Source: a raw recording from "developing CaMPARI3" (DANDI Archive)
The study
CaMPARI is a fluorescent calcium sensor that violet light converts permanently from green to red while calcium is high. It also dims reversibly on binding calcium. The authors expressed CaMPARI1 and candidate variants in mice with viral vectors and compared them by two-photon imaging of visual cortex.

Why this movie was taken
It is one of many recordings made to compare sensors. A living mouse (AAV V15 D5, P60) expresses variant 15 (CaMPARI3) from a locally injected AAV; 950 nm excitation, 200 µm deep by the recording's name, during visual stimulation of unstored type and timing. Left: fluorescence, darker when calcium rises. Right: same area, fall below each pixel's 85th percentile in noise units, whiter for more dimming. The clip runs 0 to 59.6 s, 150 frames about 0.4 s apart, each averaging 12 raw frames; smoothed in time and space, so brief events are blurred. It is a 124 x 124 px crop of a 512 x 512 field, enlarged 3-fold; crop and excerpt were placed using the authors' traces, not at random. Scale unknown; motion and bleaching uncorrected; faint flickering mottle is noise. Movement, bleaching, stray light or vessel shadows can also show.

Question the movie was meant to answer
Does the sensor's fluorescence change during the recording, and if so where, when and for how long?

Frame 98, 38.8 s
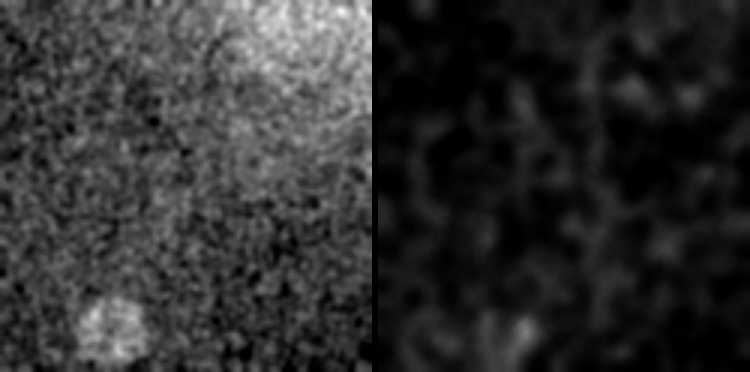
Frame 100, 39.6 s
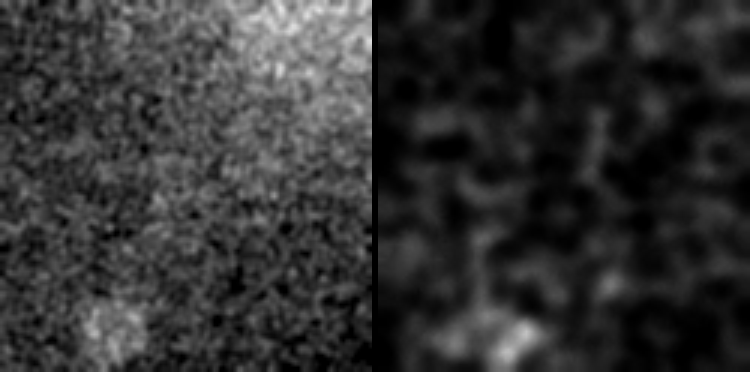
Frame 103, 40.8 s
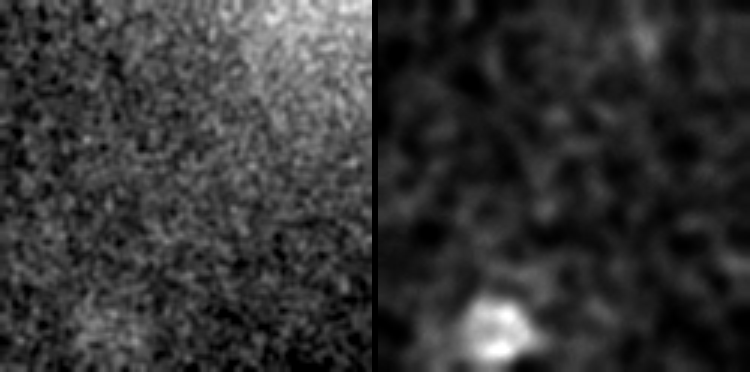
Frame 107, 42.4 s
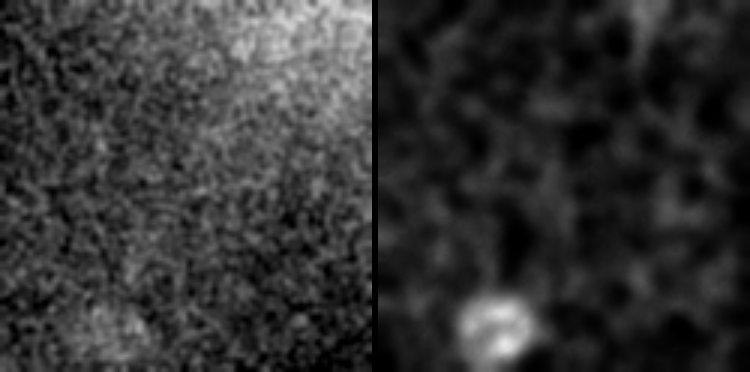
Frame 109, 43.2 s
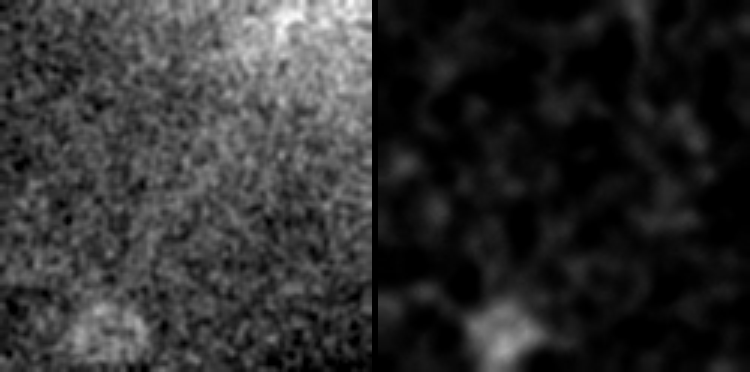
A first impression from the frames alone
The neuron gives one large, reversible calcium response, in one of five cycles. Seen: dimming starts on one side of the soma at 38.8 s, fills the rounded cell by 40.8 s, becomes a ring by 42.4 s and is faint by 45.6 s. By the earlier notes, the soma loses about 18-19%, against about 9% in the brighter upper-right glow and 6% in the neuropil, so shared light loss cannot explain most of it. Established: CaMPARI dims when it binds calcium. Inference: a spike burst fills the cytoplasm with calcium in the fourth cycle only, because of stimulus preference or a change in arousal. The first cycle, with similar neuropil dimming, gave no comparable cell response, so the strength of the shared event alone does not predict this cell's response.

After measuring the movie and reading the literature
A nerve cell dims strongly during one stimulus cycle
One labelled nerve cell in mouse visual cortex briefly lost almost a fifth of its light, as expected if calcium rose inside it, in one of five regular 12-second cycles, and it dimmed more weakly in three of the other four.

First, what is missing: there is no stimulus log, reference fluorophore, z-shift estimate or repeat of the same stimulus for this cell. The dimming is seen; calcium, stimulus and preference are inferred.

The one neuron at the lower left dims strongly and reversibly. It falls 19% at frame 104, against 9% in its ring and 7% in wider neuropil, for about 5 s at half depth. Its contrast more than halves with no change in fitted radius. None of 63 discs of the same size elsewhere does anything similar, so shared light loss cannot explain most of it.

Three details of the first reading fail. The response is not confined to one of five cycles: in 4 of 5 the cell falls further than all 63 discs, with the fourth cycle two to three times the others. The one-sided start is within noise. The late ring is what uniform fractional dimming of a cell with a dim centre would give.

Movement is the serious rival. A 1-2 pixel displacement and weaker tissue texture accompany the event, and the cell's contrast correlates with its position at other times, enough to predict perhaps a third of the loss. Against this, the shift peaks during recovery and simulated lateral shifts barely change the soma. An axial contribution remains possible.

The cycle looks like a stimulus. A 12 s period fits the background in 6 of 6 movies from four mice, with similar phase from recording start in five. Earlier papers used 4 s gratings and 8 s blanks in eight directions. But their five repeats would last 480 s and this recording lasts 321 s, so the protocol is not the same in full. In the second field of this mouse the largest event comes exactly eight cycles later, but other lags also correlate, and background amplitudes by position do not match. Direction preference and trial variability or arousal are about equally likely.

Could processing create it? Temporal smoothing and 12-frame averaging blur the time course but cannot create a cell-shaped fall of this size. Selection matters more: crop and excerpt were chosen for the clearest dip, so 'one large event' says nothing about how often such events occur.

The CaMPARI3 paper was not found. Stimulus-selective dimming of single V1 neurons is reported for CaMPARI1 and CaMPARI2, with median peaks near 7-10%. This is one larger example, from a selected clip, with variant 15: ordinary biology and a useful sensor demonstration.

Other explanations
1. Tissue movement, especially axial, is the main cause (~14%). For: displacement, loss of texture, and the amplitude-position correlation listed above. Against: radius unchanged; displacement greatest at frames 106-110 while the cell recovers; a simulated 2 px lateral shift changes the soma mean by 0.5%. A stimulus-locked z component may inflate the dip; not tested.
2. Shared light loss (haemodynamic, laser, bleaching): ~2% for the soma, since background falls only 6-9%; it may cause part of the background dip, untested.
3. Stray screen light: ~1%; dip grows with brightness from 9 to 23 units.
4. Arousal, sensory adaptation or trial variability rather than direction sets the size (~50% versus 45% for direction). Cycles 1 and 4 have equal neuropil dips (7.4, 7.1%) but soma dips of 10.7 and 19.0%, which argues only against a common gain.
5. Smaller dips are neuropil contamination (~20%): they remain after ring subtraction and exceed 63 of 63 discs in cycles 1, 3 and 5, but a shared multiplicative loss would also shrink contrast a little.

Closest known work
Nearest: PMC9871923 (opened). Same: green CaMPARI1/2 dimming in V1 neurons, eight 4 s gratings with 4 or 8 s grey, 950 nm, 30 Hz; tuned and oriented cells; median peak responses -0.105 and -0.072; the Fig. 4A caption describes traces of such cells. Differs: not variant 15.
PMC6202339 (opened). Same: CaMPARI2 responses in V1 to eight directions, 4 s plus 8 s blank; the Fig. 4b caption describes selective and broadly tuned cells. Differs: CaMPARI2.
PMC5519560 (opened): V1 neuropil grating responses more reliable than somatic ones; OGB and GCaMP6s.
PMC10570384 (not opened; abstract opening): CaMPARI snapshots in freely moving mice.
Left as new: only that variant 15 shows such an event, in one cell here.

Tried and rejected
One-sided onset: within noise. Ring as subcellular pattern: core and shell dim alike. Dark clipping: none in soma. Uniform stray light: dip scales with brightness. An 8 s cycle: explains 2-9% of background variance. Eight-cycle repeat: not specific to that lag, not supported by background amplitudes. Pure lateral shift: simulated effect too small, though amplitude and position do correlate.

